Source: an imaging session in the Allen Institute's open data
# Faint gratings excite, and fast ones suppress, most inhibitory neurons in upper visual cortex

Cortical inhibition is often pictured as a brake that presses harder as the input grows. In this mouse, most inhibitory neurons in the upper layers of primary visual cortex did the reverse. They were already active in front of a blank grey screen. A grating of only 5% contrast excited 60% of them. A bold grating drifting at eight cycles per second pushed 71% of them below their grey-screen level.

Part of this is expected, because one class of interneuron is known to like faint stimuli and to be suppressed by bold ones. The surprises are how many cells behaved this way and how much the speed of the grating mattered. Suppression also outlasted slow gratings but lifted quickly after fast ones, which suggests that they quieten the circuit by different routes.

## The cells and the experiment

Cortical inhibitory neurons fall into a few families. Parvalbumin (PV) cells inhibit the cell bodies of excitatory neurons, and somatostatin (SST) cells inhibit their dendrites. VIP cells mainly inhibit SST cells, which inhibit them in return. Lamp5 cells dominate layer 1, and Sncg cells form a small fifth family. Here the calcium indicator jGCaMP8s was targeted to all inhibitory neurons, so the families were seen together but could not be told apart. Every family assignment below is a guess.

The recording followed 489 cell bodies for about an hour in a five-month-old male mouse. They lay in eight planes, 40 to 312 µm beneath one 400 µm square of cortex, and were imaged 10.6 times per second. The mouse had no task. It ran on a disc half of the time, typically at 50 cm/s.

It saw 1,094 gratings drifting in eight directions, each for 2 s with 1 s of grey between. Two blocks varied contrast from 5% to 80% at a drift rate of 1 Hz. Two varied drift rate from 1 to 15 Hz at 80% contrast. Six minutes of grey screen divided the session in half, and 26 blank trials were scattered among the gratings. The cells' responses showed that the logged stimulus times ran 20 s early, and all times here allow for that. Which grating each logged code stood for was inferred, then checked against the responses.

Activity is given as ΔF/F, the percentage by which a cell's fluorescence exceeds its own baseline. That baseline is not zero firing, so differences mean more than ratios.

## Weak input recruits inhibition and fast input withdraws it

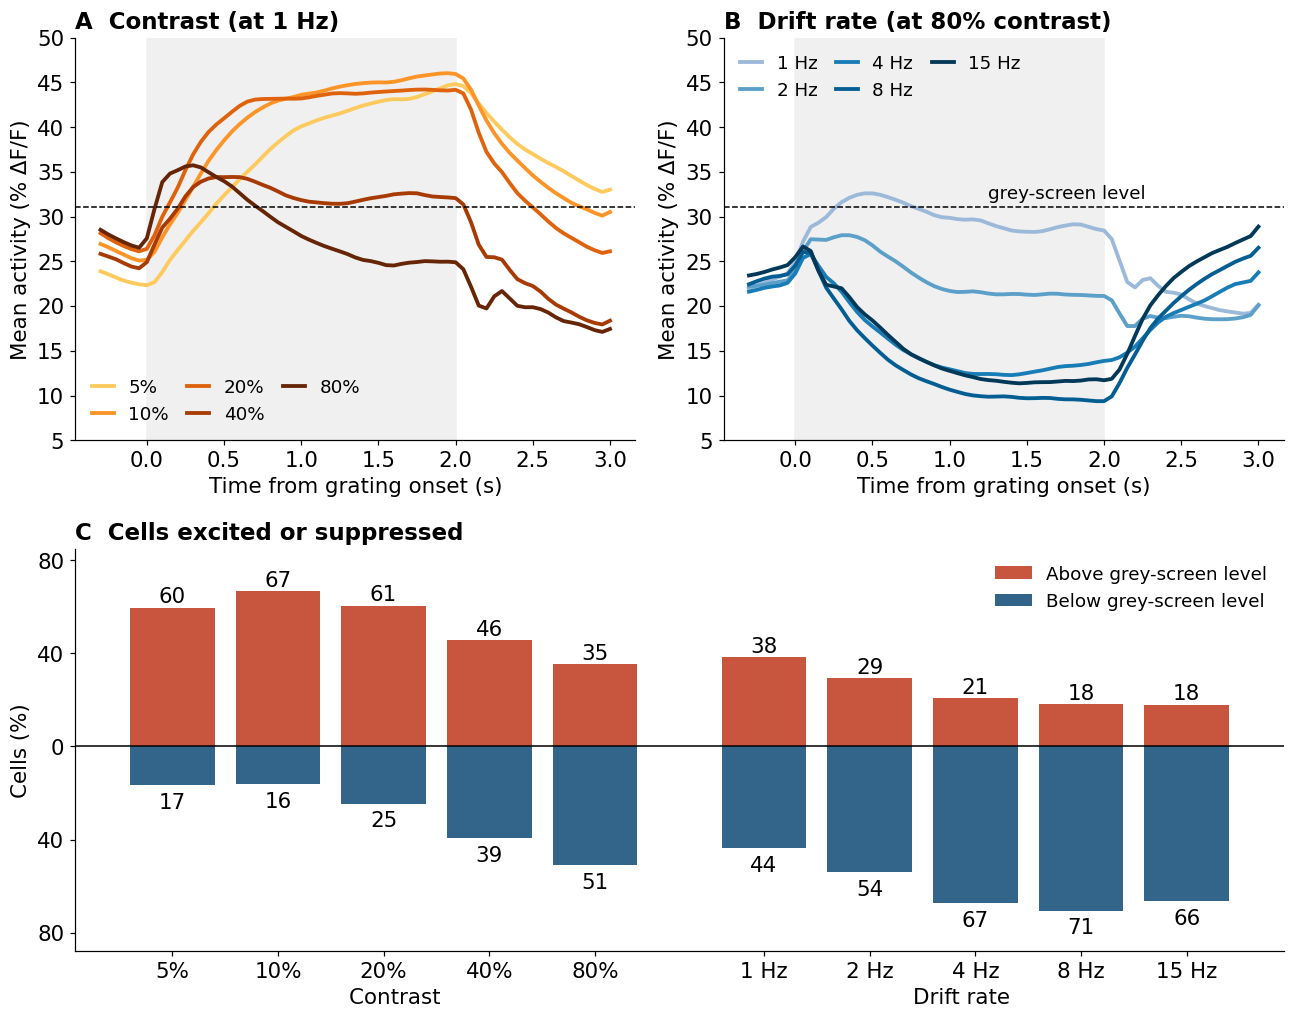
On the grey screen the average cell sat at 31% ΔF/F. It rose to 44% during gratings of 10% contrast and fell to 27% at 80% contrast. Speeding up the bold grating lowered it much further, to 22% at 2 Hz, 14% at 4 Hz and 11% at 8 Hz. Activity declined significantly with contrast in 353 cells (72%), and with drift rate in 397 (81%).

Excitation and suppression had different time courses. At 5% contrast the population climbed slowly, reaching half its rise in 0.6 s and still climbing when the grating ended. At 80% it rose at once, peaked at 0.3 s and then sank. At 8 Hz the opening excitation shrank to a blip, and the fall was half complete in about 0.45 s.

The fractions in the figure allow for running, and the pattern held in both running and still trials. It is not slow drift, since the 8 Hz level was 11% ΔF/F in each half of the session. Against the interleaved blank trials, 51% of cells were excited at 5% contrast and 73% were suppressed at 8 Hz. Nor does it come from the glow of the surrounding fibres, the neuropil. Without subtracting that glow the two fractions were 78% and 80%, and in the third of cells that stood out most brightly from it they were 57% and 80%. The neuropil, made of inhibitory axons and dendrites, itself dimmed at 4 Hz and above.

With similar slow gratings, Millman and colleagues (eLife, 2020) found that VIP cells respond at low contrast and SST cells at high contrast. But VIP cells are a minority of interneurons and are unlikely to make up 72% of this sample. The preference for faint stimuli probably extends to other families. The same study found many low-contrast-preferring excitatory cells in layer 2/3, and interneurons that pool their output could inherit the preference. Bugeon and colleagues (Nature, 2022) found that gratings suppressed Sncg cells and some Lamp5 and VIP cells, but excited almost all responsive PV and SST cells. Their gratings lasted only 0.5 s, however, and here the suppression by slow gratings took longer than that to emerge.

## Two groups prefer opposite contrasts, but both decline with speed

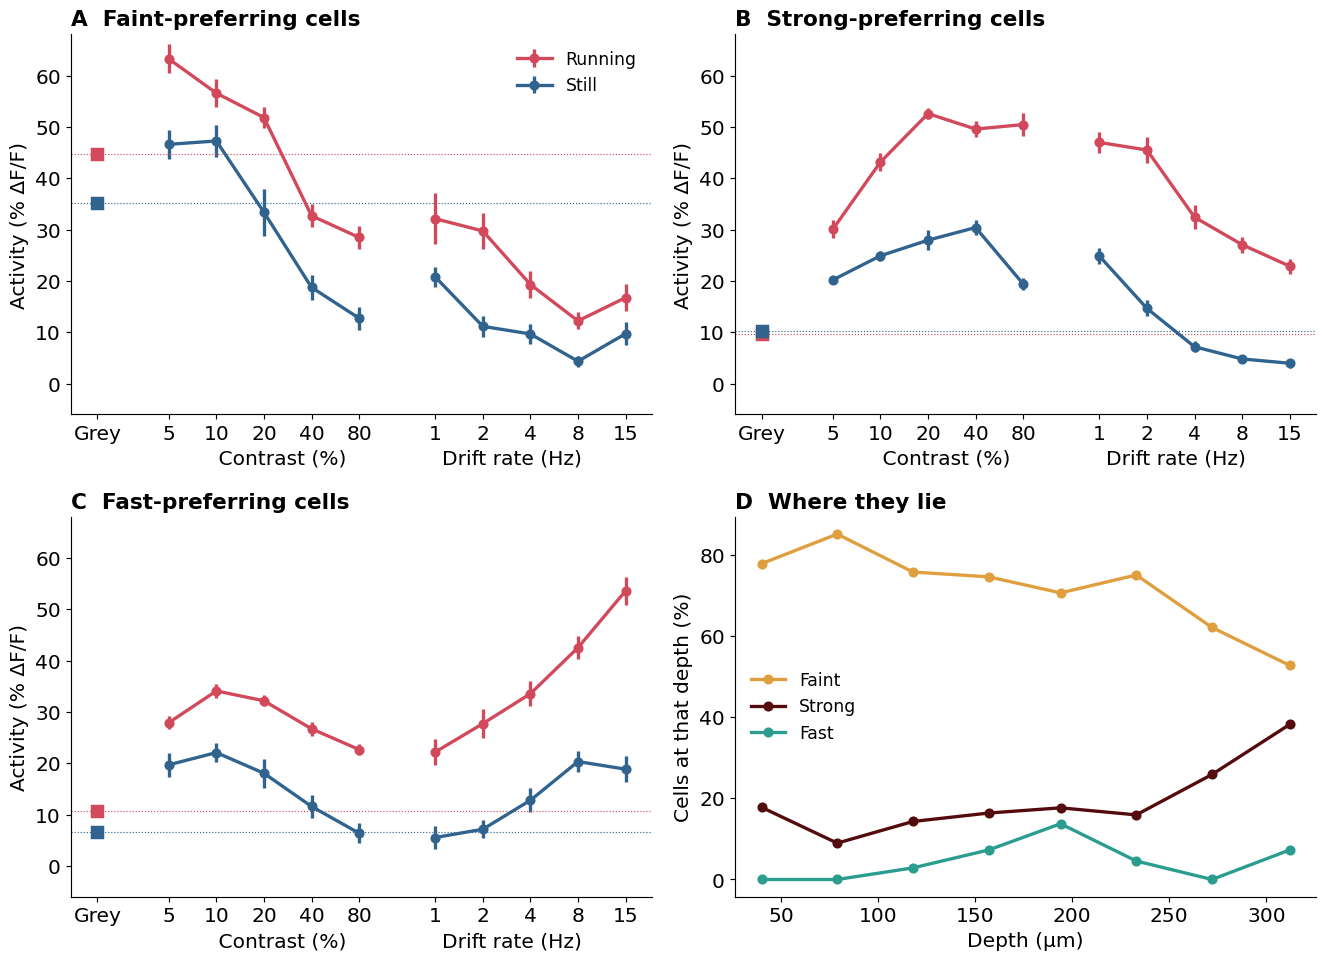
The 353 faint-preferring cells were active on grey (38% ΔF/F), rose to 48% at the lowest contrast and fell to 23% at the highest. Another 92 cells (19%) preferred strong contrast. They were quiet on grey (6% ΔF/F) and climbed from 15% at the lowest contrast to 41% at the highest. Of these, 63 kept their preference without neuropil subtraction. Panels A to C show cells chosen from the first half of the session and measured in the second, so the curves are not products of selection. The groups are two sides of a continuum, and a fifth of the cells that preferred strong contrast in the first half preferred faint in the second.

Strong-preferring cells became commoner with depth, from 13% of cells in the top three planes to 32% in the bottom two. They resemble SST cells. For contrast, the familiar mechanism is a natural guess: a bold grating recruits these cells, and they inhibit the other interneurons. It is probably only part of the story. Between 20% and 80% contrast the faint-preferring cells fell from 44% to 23% ΔF/F, while the strong-preferring cells, already near their plateau, rose only from 36% to 41%.

That account fails for speed. If strong-preferring cells caused the deeper suppression at high drift rates, they should become more active there. Instead 70 of the 92 became less active, and the group fell from 38% ΔF/F at 1 Hz to 19% at 8 Hz. In the still mouse, an 8 Hz grating left them close to their grey-screen level while the faint-preferring cells dropped from 34% to 2%. The deepest suppression came when its presumed source was only weakly active.

A small set of cells, overlapping both groups, did prefer speed. Thirty-six were excited by fast gratings and more so than by slow ones, and 21 of them (4% of all cells) kept that preference without neuropil subtraction. During running these 21 rose from 24% ΔF/F at 1 Hz to 59% at 15 Hz. None lay among the 112 cells of the top two planes. They might supply some of the missing inhibition, but they were far less active in the still mouse (24% at 15 Hz), when suppression of the rest was just as evident.

My guess is that fast gratings withdraw excitation from the upper layers, perhaps through inhibition in layer 4 or below, out of view. In current models of cortex, inhibitory firing depends so heavily on local excitatory firing that the two fall together (for example, a model of surround suppression in eNeuro, 2025). Excitatory cells were not recorded here, so this is untested.

## Running amplifies the strong-preferring cells only when there is something to see

During gratings, running went with higher activity in 76% of cells and lower activity in 9%. On the grey screen the population was more divided, with 42% higher and 23% lower. The shorter grey period explains only part of that gap, since equally short stretches of gratings showed a rise in 66% of cells.

The two groups responded to running differently. Faint-preferring cells gained with or without a stimulus, from 34% to 42% ΔF/F on grey and from 12% to 30% at the highest contrast. Strong-preferring cells barely changed on grey, from 4% to 6%, but went from 26% to 51% at the highest contrast. As a result, a bold slow grating suppressed the population as a whole only in the still mouse (15% ΔF/F, against 28% on grey). During running it left the average about where it was on grey (35% against 34%).

A popular model holds that running excites VIP cells, which silence SST cells. If the strong-preferring cells are SST cells, this session contradicts it, because both groups rose together. It agrees with reports that running enhances SST activity during visual stimulation (Pakan and colleagues, eLife, 2016; Dipoppa and colleagues, Neuron, 2018). A plausible mechanism is that arousal signals excite many faint-preferring cells directly, whereas strong-preferring cells mainly inherit a larger visual response from excitatory neighbours. Without pupil measurements, running and arousal cannot be separated.

## Suppression outlasts slow gratings but lifts quickly after fast ones

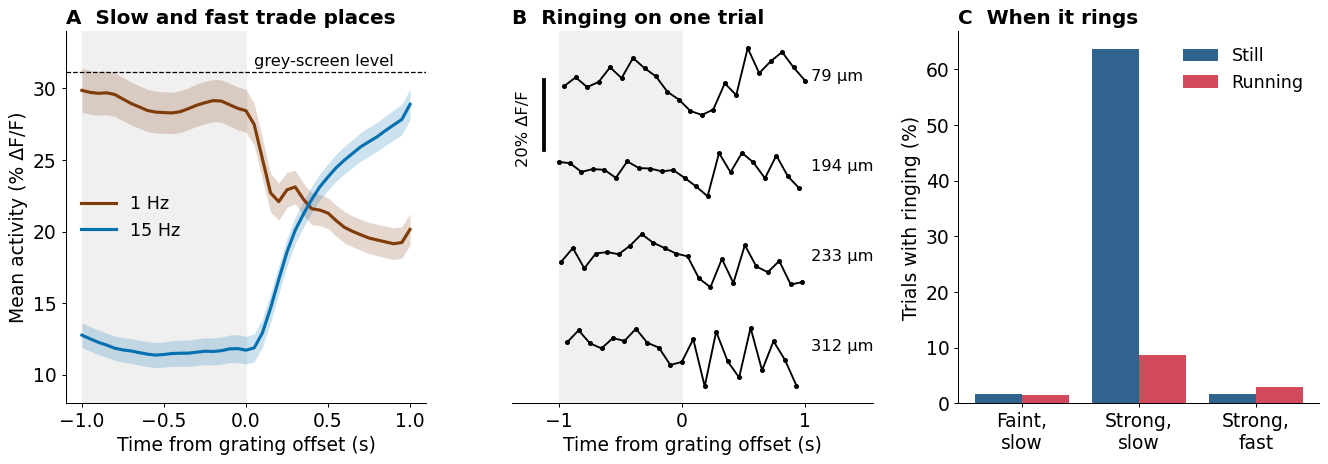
When a bold 1 Hz grating ended, the population fell from 29% to 19% ΔF/F within a second, moving away from its grey-screen level. When a 15 Hz grating ended, it rose from 12% to 27%, most of the way back to that level. The two traces crossed about 0.4 s after the screen turned grey. In 290 cells (59%), activity late in the gap was higher the faster the preceding grating had been. The crossing appeared in both halves of the session and in both running and still trials. Lingering indicator signal cannot explain it, because that would preserve the order of the two traces.

Over half of the fall after a slow grating came from strong-preferring cells simply switching off, from 38% to 9% ΔF/F. The lasting effect lay in the faint-preferring cells. They stayed suppressed after a 1 Hz grating, going from 25% to 22%, but recovered from 9% to 30% after a 15 Hz one.

The after-effect carried into the next grating. Population activity was about 9 points of ΔF/F lower after an 80% grating than after a 5% grating, a quarter of the mean level. It was about 5 points higher after a 15 Hz grating than after a 1 Hz one. The effect of contrast was still present two gratings later, at about half its size, whereas that of drift rate was no longer detectable. Spiking inferred from the calcium signal showed significant carry-over only early in the next grating, so the later part may be residual calcium.

Fast gratings thus suppressed the cells more deeply than slow ones but left less of a trace. A likely reading is that bold slow gratings drive the pathway hard and leave it adapted, through depressed synapses or slow inhibition. Fast gratings seem mainly to hold the cells down while they last. A retinal afterimage, which slow bars should produce more readily than fast ones, could also contribute.

## In the still mouse, the end of a slow grating makes the circuit ring

When a 1 Hz grating of 40% or 80% contrast disappeared, the population often oscillated for a few cycles at roughly 4 to 5 Hz, near the fastest rhythm this imaging can follow. Panel B shows a strong example, averaged over the cells at each of four depths. On average, activity dipped about 0.2 s after the offset and peaked at about 0.3 and 0.5 s.

Ringing, defined as more 3–5 Hz fluctuation than in 99% of grey-screen samples, followed 56 of 88 such offsets in the still mouse (64%). It followed only 9 of 104 during running. Even in the still mouse, it followed just 1 of 61 fast gratings and 1 of 63 faint ones. The first peak had the same sign in 78% of cells and appeared in every plane. That, and its dependence on the stimulus, argues against brain movement.

Visually evoked rhythms near 5 Hz are known from electrical recordings in mouse visual cortex, and they strengthen with familiarity (Gao and colleagues, Journal of Neuroscience, 2021). This session shows that interneurons throughout the upper 300 µm take part. It also shows that a large change on the screen is not enough, since fast gratings of 80% contrast almost never triggered the rhythm when they ended. My guess is a rebound in the loop between thalamus and cortex when strong drive stops abruptly, with arousal damping the rebound. This would fit the idea that fast gratings supply little such drive.

## The groups are visible without a stimulus

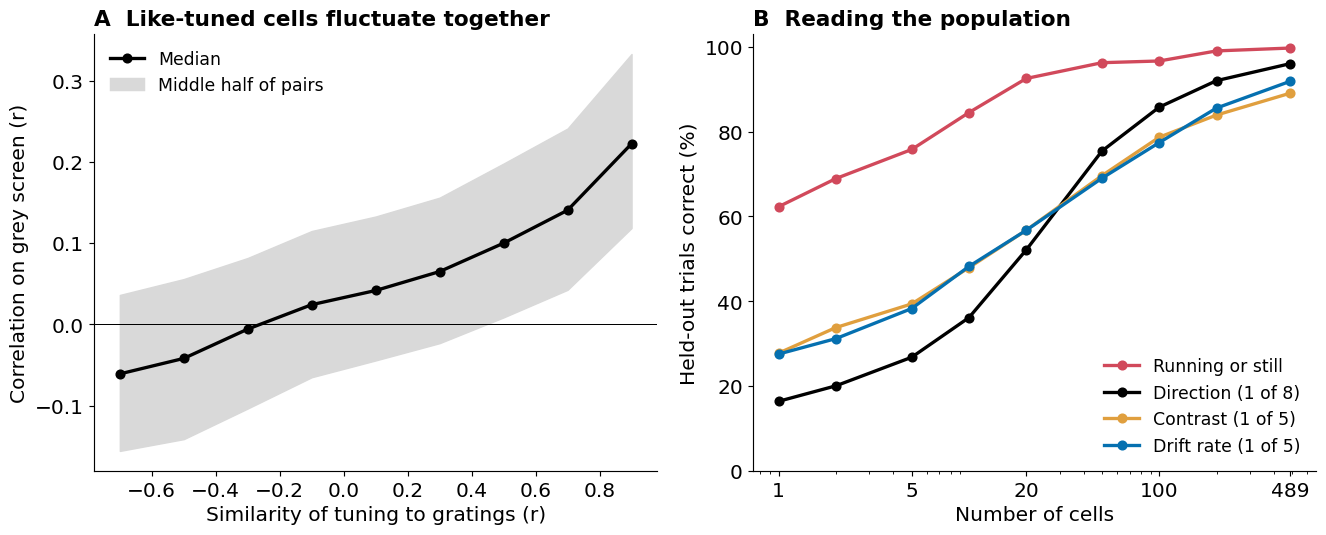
On the grey screen, the largest shared fluctuation accounted for 20% of the variance and followed running (correlation 0.77). With running accounted for, cells that had similar tuning to gratings still fluctuated together. Across all pairs, tuning similarity and grey-screen correlation were related with r = 0.46, where shuffling gave values within about 0.04 of zero. The relation was 0.44 for cells in different planes and more than 100 µm apart. It fell to 0.22 when everything shared with the local neuropil was removed, a severe test that also discards real common activity.

Six minutes of grey were enough to tell the groups apart. From the pattern of its co-fluctuations alone, a strong-preferring cell could be distinguished from a faint-preferring one in 94% of comparisons, in planes not used to learn the rule.

The groups did not alternate, however. Correlations averaged 0.16 among faint-preferring cells, 0.09 among strong-preferring cells and 0.03 between the two (0.20 without neuropil subtraction). Any mutual inhibition produced no clear see-saw at rest. Molecularly related interneurons are known to share spontaneous fluctuations (Bugeon and colleagues), so common inputs to each family probably shape both its resting activity and its tuning.

## Twenty cells are enough to reveal running, and about a hundred to reveal direction

Twenty randomly chosen cells told running from stillness on 93% of held-out trials. The same number identified which of eight directions a bold grating moved in on 52% of trials, against 12.5% by chance. One hundred cells reached 86% and the full population 96%. The full population identified contrast on 89% of trials and drift rate on 92%, against 20% by chance.

For bold gratings, the strong-preferring minority carried more direction information per cell. Twenty of them scored 73%, against 43% for twenty faint-preferring cells, an advantage that almost vanished at 5% contrast. Yet direction remained readable from the whole population at that contrast (82% correct), with most errors being the exact opposite direction. It also survived the deep suppression at 8 Hz (92%). Fast gratings therefore lower inhibitory activity without erasing its pattern.

Interneurons probably acquire these biases by sampling unevenly from tuned excitatory neighbours. The information was not confined to cell bodies, since the neuropil alone gave 91% for bold gratings, and eye movements may have contributed.

## What remains open

This is one patch of cortex in one mouse. Calcium imaging favours active, brightly labelled cells and reports fast-firing PV cells imperfectly, so the fractions describe the visible cells, not all interneurons. Drift rate was varied only at high contrast, and contrast only at the slowest rate, so the effect of a faint, fast grating is unknown.

Within those limits, inhibitory activity in the upper layers was greatest for faint slow patterns, shifted towards a minority that is commoner at depth for bold slow ones, and largely withdrew for fast ones. Recording excitatory cells during the same fast gratings would show whether that withdrawal releases them, or whether the whole upper cortex goes quiet together.

